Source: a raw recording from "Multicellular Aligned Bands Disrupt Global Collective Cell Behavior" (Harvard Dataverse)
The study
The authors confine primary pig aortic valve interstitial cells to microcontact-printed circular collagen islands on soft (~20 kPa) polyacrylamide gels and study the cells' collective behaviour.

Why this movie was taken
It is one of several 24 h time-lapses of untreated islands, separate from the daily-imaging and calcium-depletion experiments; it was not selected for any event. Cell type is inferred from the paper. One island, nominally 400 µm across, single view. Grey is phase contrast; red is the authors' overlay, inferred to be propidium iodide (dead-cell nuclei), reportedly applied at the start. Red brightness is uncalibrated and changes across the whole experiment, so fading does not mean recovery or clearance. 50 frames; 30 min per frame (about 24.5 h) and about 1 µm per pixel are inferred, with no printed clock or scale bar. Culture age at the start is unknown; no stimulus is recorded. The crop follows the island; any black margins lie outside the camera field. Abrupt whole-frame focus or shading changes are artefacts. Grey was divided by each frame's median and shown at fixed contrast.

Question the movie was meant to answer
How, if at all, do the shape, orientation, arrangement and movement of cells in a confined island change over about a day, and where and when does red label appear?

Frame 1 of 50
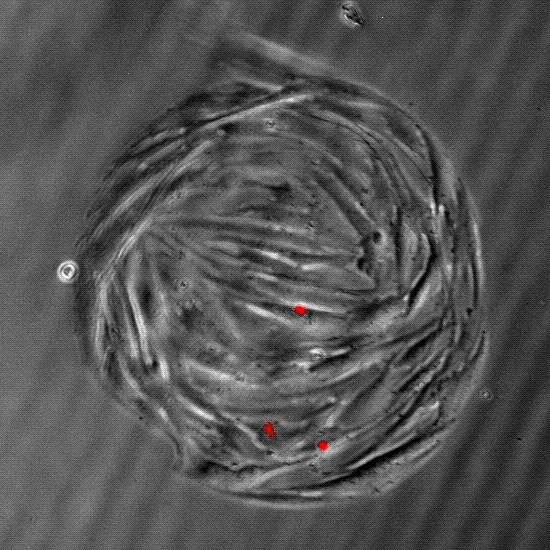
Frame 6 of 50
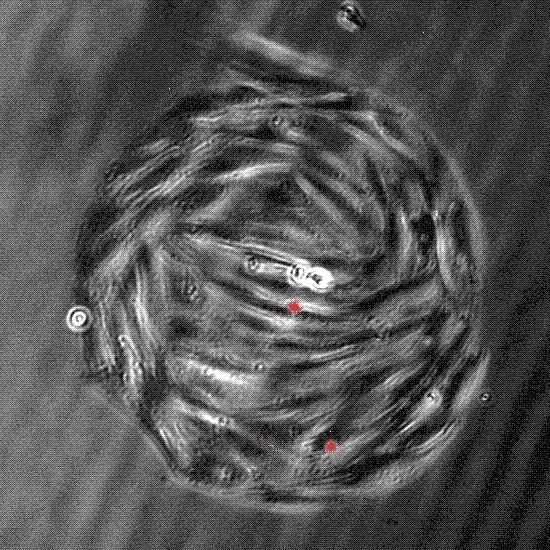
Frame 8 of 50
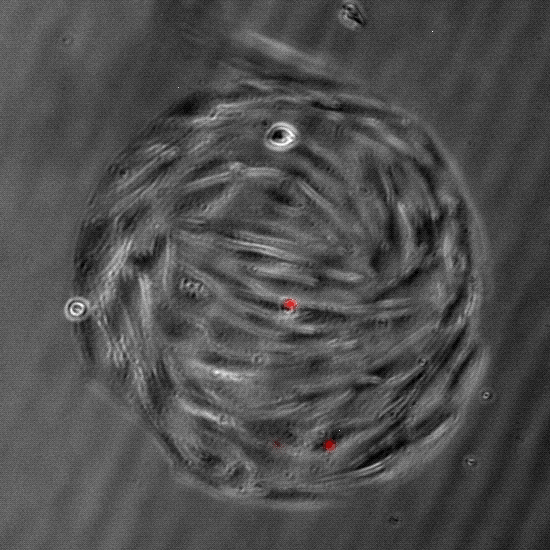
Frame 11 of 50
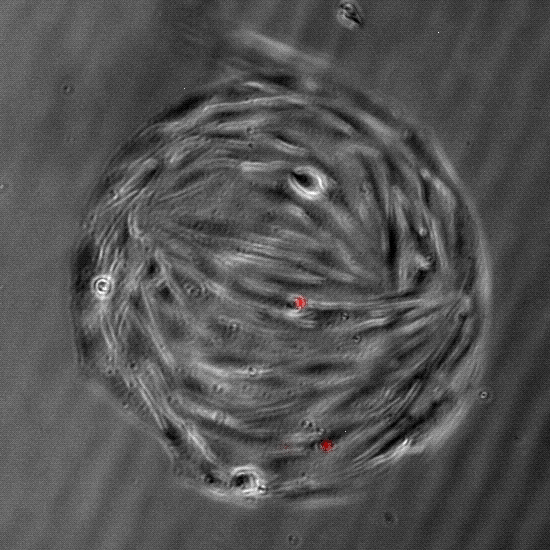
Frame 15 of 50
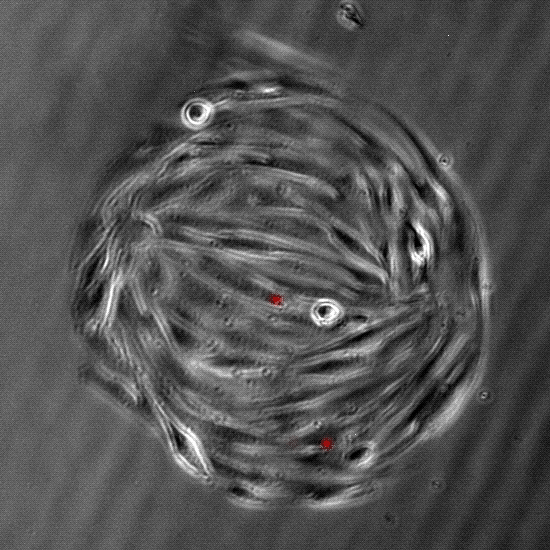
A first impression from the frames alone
The defect pair and band tilt clockwise while outer cells creep counter-clockwise. My notes say the pattern did not turn with the outer ring. By eye it seems to turn slightly the other way. At the start the line from the left-flank fan to the converging end is nearly level. In the last hours the fan sits higher against the upper-left rim, the converging end lies lower, and band cells slope more steeply. The axis changes by very roughly 20-30 degrees. A rim of cells moving one way while their orientation field rotates the other way means director rotation is decoupled from cell transport, for example through tilted division, neighbour exchange or chiral active stress. This is inference, because the defect cores are diffuse and wander.

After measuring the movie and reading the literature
Cell pattern tilts against slow cell circulation
Over about a day on one round island of heart-valve cells, the pattern of cell orientations tilted about 11 to 16 degrees clockwise while the outer cells drifted on average about 10 to 16 degrees counter-clockwise, so the pattern was not simply carried round by those cells.

Missing first: no nuclei were tracked and no division angles measured, so the flow is an average and the mechanism is untested. The tilt is not statistically separable from slow wandering (3.5 h steps, t=-1.6 and -1.1).

Elongated cells lying along the edge of a disc must form two places where orientation breaks, joined by an aligned band. Is this pattern carried round by the cells?

In the main movie it turned clockwise. The defect-pair axis went from -11.4° in the first ten frames to -27.5° in the last ten, and the central band from -11.5° to -22.6°. That is below the first reader's 20-30°. Focus, stripes, filter scale and assumed centre do not produce it; outward movement of the left defect explains part of the axis change but not the band's.

Outer cells drifted the other way on average, +10.5° to +16°. This number pools frames and sectors, and the motion is patchy, with some sectors zero or clockwise; a few fast streams could produce it. Inside half the radius the estimate is +10° to +13.5°, but its range barely excludes zero. It comes mainly from the second half, whereas the axis turned mostly in the first. Opposition between outer cells and pattern is therefore firmer than opposition inside the band.

The opposition appears in 2 of 4 islands. In island 2-2 it is larger, axis 37° clockwise against outer cells +24 to +34°, but most of the turn is one early step in a poorly ordered, incompletely covered island. In 17-2 and 5-2 the axis barely moves, and in 5-2 the innermost orientation turned 14° with the cells. What holds in 4 of 4 is only that the defect axis made no net counter-clockwise turn.

The mechanism is open. Orientation in a fluid of elongated cells responds to stretching as well as rotation (established knowledge). Stretching in the main band pushes clockwise but with a coefficient of 1 does not outweigh the second-half rotation. It has the wrong sign in 2-2's first half and is present without turning in 17-2. Wander, core migration, cell exchange or a chiral torque could contribute (inference). The clear mean drifts are all counter-clockwise and late ring tilt is clockwise in 4 of 4, a lead towards handedness from islands that may share a dish.

The source paper could not be opened. The nearest opened work gives two-defect discs of spindle-shaped cells at equilibrium; left as new is the axis turning against outer-cell drift in 2 of 4 islands. I regard this as a modest instance of known active-nematic behaviour.

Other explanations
1. Random wander of the defects that happened to be clockwise (compatible with the above): t of -1.6 and -1.1 on 3.5 h steps; two siblings show no clockwise turn. About 60% as the reason for the sign.

2. Chiral active stress with fixed handedness. For: every mean drift whose range excludes zero is counter-clockwise, at one or more radii in 4 of 4 islands; the outer-ring director at r>0.8R tilts clockwise from the tangent in frames 41-50 in 4 of 4 (-1.5 to -8°). Against: axis turns in 2 of 4; rim drift in 17-2 is zero (+0.4° [-12, 12]); inner drift in 2-2 is not distinguishable from zero; the main rim tilt shrinks while the axis turns (-8.4 to -1.5°); islands may share a dish. About 12%.

3. Tilted division or neighbour exchange. Dividing cells are visible; angles not measured. About 15%.

4. Left core moving outward to the edge. Seen; explains part of the axis change but not the 11° in the central director.

5. Artefact in the tilt from focus, shading, centring or filter scale. Tested and small. About 3%.

6. Artefact of averaging in the flow. PIV pools about 24 frame pairs and all sectors, so a few fast cells or streams can produce a mean drift that most cells do not share; halos and low correlations add risk. Raw and background-subtracted signs agree. About 20%.

7. Rigid co-rotation. Excluded by sign in the main movie if the flow is right; not excluded for the innermost director of 5-2.

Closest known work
- PMC8767198 (opened), nearest: reviews Duclos et al. 2017, in which spindle-shaped cells in a disc hold two +1/2 defects at an energy-minimising radius (5^-1/4, about 0.67R), with an equivalent two-defect disc formula to the one I fitted. Same geometry and defects. It treats equilibrium positions. Left as new: only the measured turning of the defect axis against mean outer-cell drift, in 2 of 4 islands.
- PMC10942803 (opened): C2C12 cells align with counter-clockwise chirality on rings, reversed by latrunculin A. Different cell and shape; no defect pair or director-versus-flow comparison in the passages read.
- PMC8854302 (opened): simulated active nematic particles in a circle with edge currents and global rotation. Not a tissue; not this opposition in the passages read.
- PMC6190404, PMC12677580 (search openings only): cell chirality on micropatterns.
- PMC5507919 (search opening only): oscillating or rotating defect states on ellipsoids, theory.
- Recalled leads that would not open: PMC7612693, PMC6421422. Chiral edge currents in nematic monolayers: recalled, not found by search.

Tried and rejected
- Pairwise polar cross-correlation: median zero in the main movie, positive means; replaced by ensemble PIV.
- Lag-2 and lag-3 ring correlations: peaks of about 0.1 or less with unstable sign at some radii; not relied on.
- The reader's 20-30°: rejected; measured 11-16°.
- Focus, stripes, centre and filter scale as cause of the tilt: rejected.
- A consistent clockwise turn across islands: rejected, 2 of 4.
- My earlier wording that no island's pattern follows its cells: narrowed to the defect-pair axis, because the r<0.3R director of 5-2 turned +14° with its cells.
- Not run, budget spent: nuclear tracking, division angles, time-resampled bootstrap, image-rotation registration.

